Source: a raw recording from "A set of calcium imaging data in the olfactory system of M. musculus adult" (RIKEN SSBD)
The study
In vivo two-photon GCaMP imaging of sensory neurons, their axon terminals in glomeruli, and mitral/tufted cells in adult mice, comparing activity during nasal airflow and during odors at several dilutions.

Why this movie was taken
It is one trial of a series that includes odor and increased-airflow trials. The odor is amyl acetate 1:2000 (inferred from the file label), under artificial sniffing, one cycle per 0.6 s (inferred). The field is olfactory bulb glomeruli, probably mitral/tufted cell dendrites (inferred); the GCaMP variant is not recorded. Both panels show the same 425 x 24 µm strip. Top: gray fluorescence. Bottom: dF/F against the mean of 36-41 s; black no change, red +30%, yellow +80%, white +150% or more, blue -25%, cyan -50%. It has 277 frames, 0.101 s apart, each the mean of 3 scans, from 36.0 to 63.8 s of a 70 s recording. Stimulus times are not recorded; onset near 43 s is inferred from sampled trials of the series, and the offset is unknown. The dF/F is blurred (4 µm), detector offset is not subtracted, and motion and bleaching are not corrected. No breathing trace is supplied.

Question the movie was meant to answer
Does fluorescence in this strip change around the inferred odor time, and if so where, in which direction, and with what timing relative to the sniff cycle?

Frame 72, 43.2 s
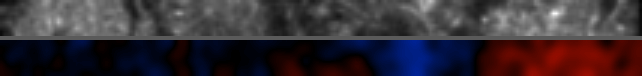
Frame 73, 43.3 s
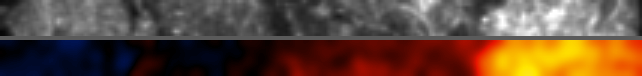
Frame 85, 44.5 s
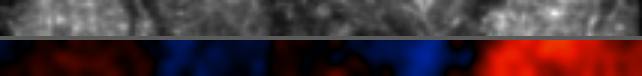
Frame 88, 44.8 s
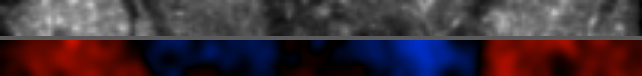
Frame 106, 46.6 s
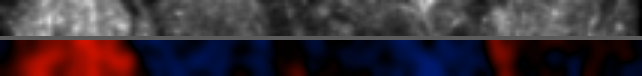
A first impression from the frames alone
One near-synchronous large burst collapses to small sniff pulses within a few sniffs. Seen: the whole territory rises from about baseline at 43.1 s to about +65-70% at 43.3 s and +120-140% near 43.5 s. It pauses near 43.9 s, is near baseline by about 45 s, and later pulses reach only about +9-13%. The first glomerulus stays driven for about 12 s, so odor probably did not stop. Known: sensory adaptation, presynaptic inhibition of axon terminals and periglomerular feedback can all shorten responses. Inference: a glomerulus-specific gate passes mainly the first sniff or two of odor and so marks odor arrival. The contrast with sustained drive in the same strip is the unusual part.

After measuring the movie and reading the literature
One region bursts, then keeps following sniffs weakly
In one mouse trial, one region of the olfactory bulb (probably a single glomerulus) flared for about a second when odor seems to have arrived, then fell back to small but steady sniff-by-sniff pulses for about 10 s while another region stayed moderately active; similar fast adaptation has been described before, and an initial surge of odor cannot be excluded.

This rests on one trial, and tests that would settle the cause (repeats, dilutions, an odor sensor, sensory-terminal imaging, drugs) could not be run.

The burst is real. The far territory, probably one glomerulus, leaves baseline at 43.15 s, peaks at +131% at 43.45 s, shows a shoulder about where the next sniff is due, and is at +8% by 44.9 s. All 14 bins across it take part, within one frame. Movement is at most 0.4 um, no frames repeat, and saturation touches only the burst peak. Averaging three scans and blurring could hide a finer onset order, not create the burst.

'Collapse' needs qualifying. The raised mean and the outsized first response disappear, but sniff pulses do not fade: 16 of 16 odor cycles exceed the median pre-odor cycle, 14 of 16 the largest, with no trend. The right edge is weaker (6 of 16 above the largest). The territory keeps reporting sniffs around a mean near or slightly below baseline, which does not support a gate passing mainly the first sniff or two.

The first glomerulus stays raised to about 56.5 s, and the far territory dips to -15% at 55.4 s in 14 of 14 bins, so odor probably lasted about 12 s. The second glomerulus looks suppressed, but its values overlap its pre-odor range, so I do not lean on it.

One measurement weakens the reader's contrast. Three other regions, one about 220 um away, also show an onset transient and fall back; only the first glomerulus is sustained. A surge of odor at valve opening is therefore a serious rival (0.25), though the first glomerulus shows no surge. A mechanical cause is unlikely: increased airflow raised the far territory only to +14%.

Fast adaptation of a strongly driven glomerulus remains the best explanation (0.65). Whether it arises in receptor neurons, their terminals or periglomerular circuits is untested, as is the proposed role of marking odor arrival.

The phenomenon is known. Moran and colleagues (PMC8059884) report strongly adapting and sustained glomeruli for the same odor under repeated inhalation, more adaptation at the highest concentration, and matching mitral/tufted calcium. PMC8578712 finds less adaptation after blocking multisynaptic excitation; PMC4585128 places longer habituation mainly in the periphery.

What might be new is the phase of the surviving pulses, about 54 degrees earlier than before odor (p = 0.0002), while four other regions do not shift. Weak pre-odor pulses and a single trial limit this, and the likely source (Iwata et al. 2017, not opened) is about phase coding. The finding is real and mostly ordinary.

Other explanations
1. Odor concentration surge at valve opening, then a lower plateau. Probability 0.25 (raised from 0.15). For: no odor-sensor record; four of six regions show an onset transient. Against: the first glomerulus shows no surge and builds up over later sniffs, and the second shows none; a less sensitive or slower receptor could hide a surge, so this is not decisive. It may also contribute alongside adaptation.
2. Odor only a brief pulse. Against: first glomerulus raised to about 56.5 s and 16 of 16 enlarged far-territory cycles to 54.8 s. Under 0.03.
3. Mechanical pulse from valve switching. Against: in the airflow movie the second glomerulus (+0.26) and middle region (+0.23) respond most, the far territory +0.14; in the odor trial the second has no burst. For: the airflow-sensitive middle region does burst in the odor trial. Under 0.05 for the far burst.
4. Movement, focus, bleaching, averaging or display. Against: shifts at most 0.4 um, no spliced frames, baseline recovered by 60 s, and the gray panel agrees. Other regions do change at the same frames, so their stillness is not an argument. Averaging three scans and a 4 um blur cannot make a +131% burst, but can hide a finer onset sequence; unsubtracted offset lowers dF/F. Under 0.02.
5. Depolarisation block or indicator nonlinearity exaggerating the burst-to-pulse contrast: untested, may add.
6. Spill light into the middle region: partial at most, since its ratio to the far signal falls from 0.40 to 0.08; spill is unlikely for x 137-155, about 220 um away.

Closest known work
PMC8059884 (passages opened; nearest). Same: mouse glomeruli, repeated inhalation at 2 Hz; for the same odor some glomeruli adapt strongly and others are sustained; transient increases just after onset; more adaptation at the highest concentration; glutamate and mitral/tufted calcium time courses match (r = 0.87 anesthetized). Different: 2-4 s odor, mostly a glutamate sensor, other odorants. Left as new: little beyond this odor, about 12 s of probable exposure, steady residual pulses, the offset dip, and an apparent sniff-phase shift, all in one trial.
PMC8578712 (passages opened): blocking multisynaptic excitation reduces adaptation after the first inhalation in many pairs; GABA-B block raises gain without changing inhalation-linked dynamics.
PMC4585128 (passages opened): habituation after 30 s odor is mainly peripheral; cites Lecoq 2009 for fast peripheral adaptation at high concentration in rat (not opened).
PMC6597857 (passages opened): inhalation-linked dynamics at 0.25 Hz, mostly with minimal adaptation.
PMC12506969 (passages opened): airflow sensing; used only to identify the likely source.
PMC4672005 (abstract in search only): mitral/tufted time courses change with concentration and adaptation.

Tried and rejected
Motion, duplicate frames and clipping as the cause. Brief odor pulse. Valve or airflow response for the far burst. Pure scatter for the middle region. Fading of later pulses. Withdrawn from my first draft: that neighbors were unaffected at the burst frames, and that suppression of the second glomerulus marks odor duration. Searches for the source paper failed.

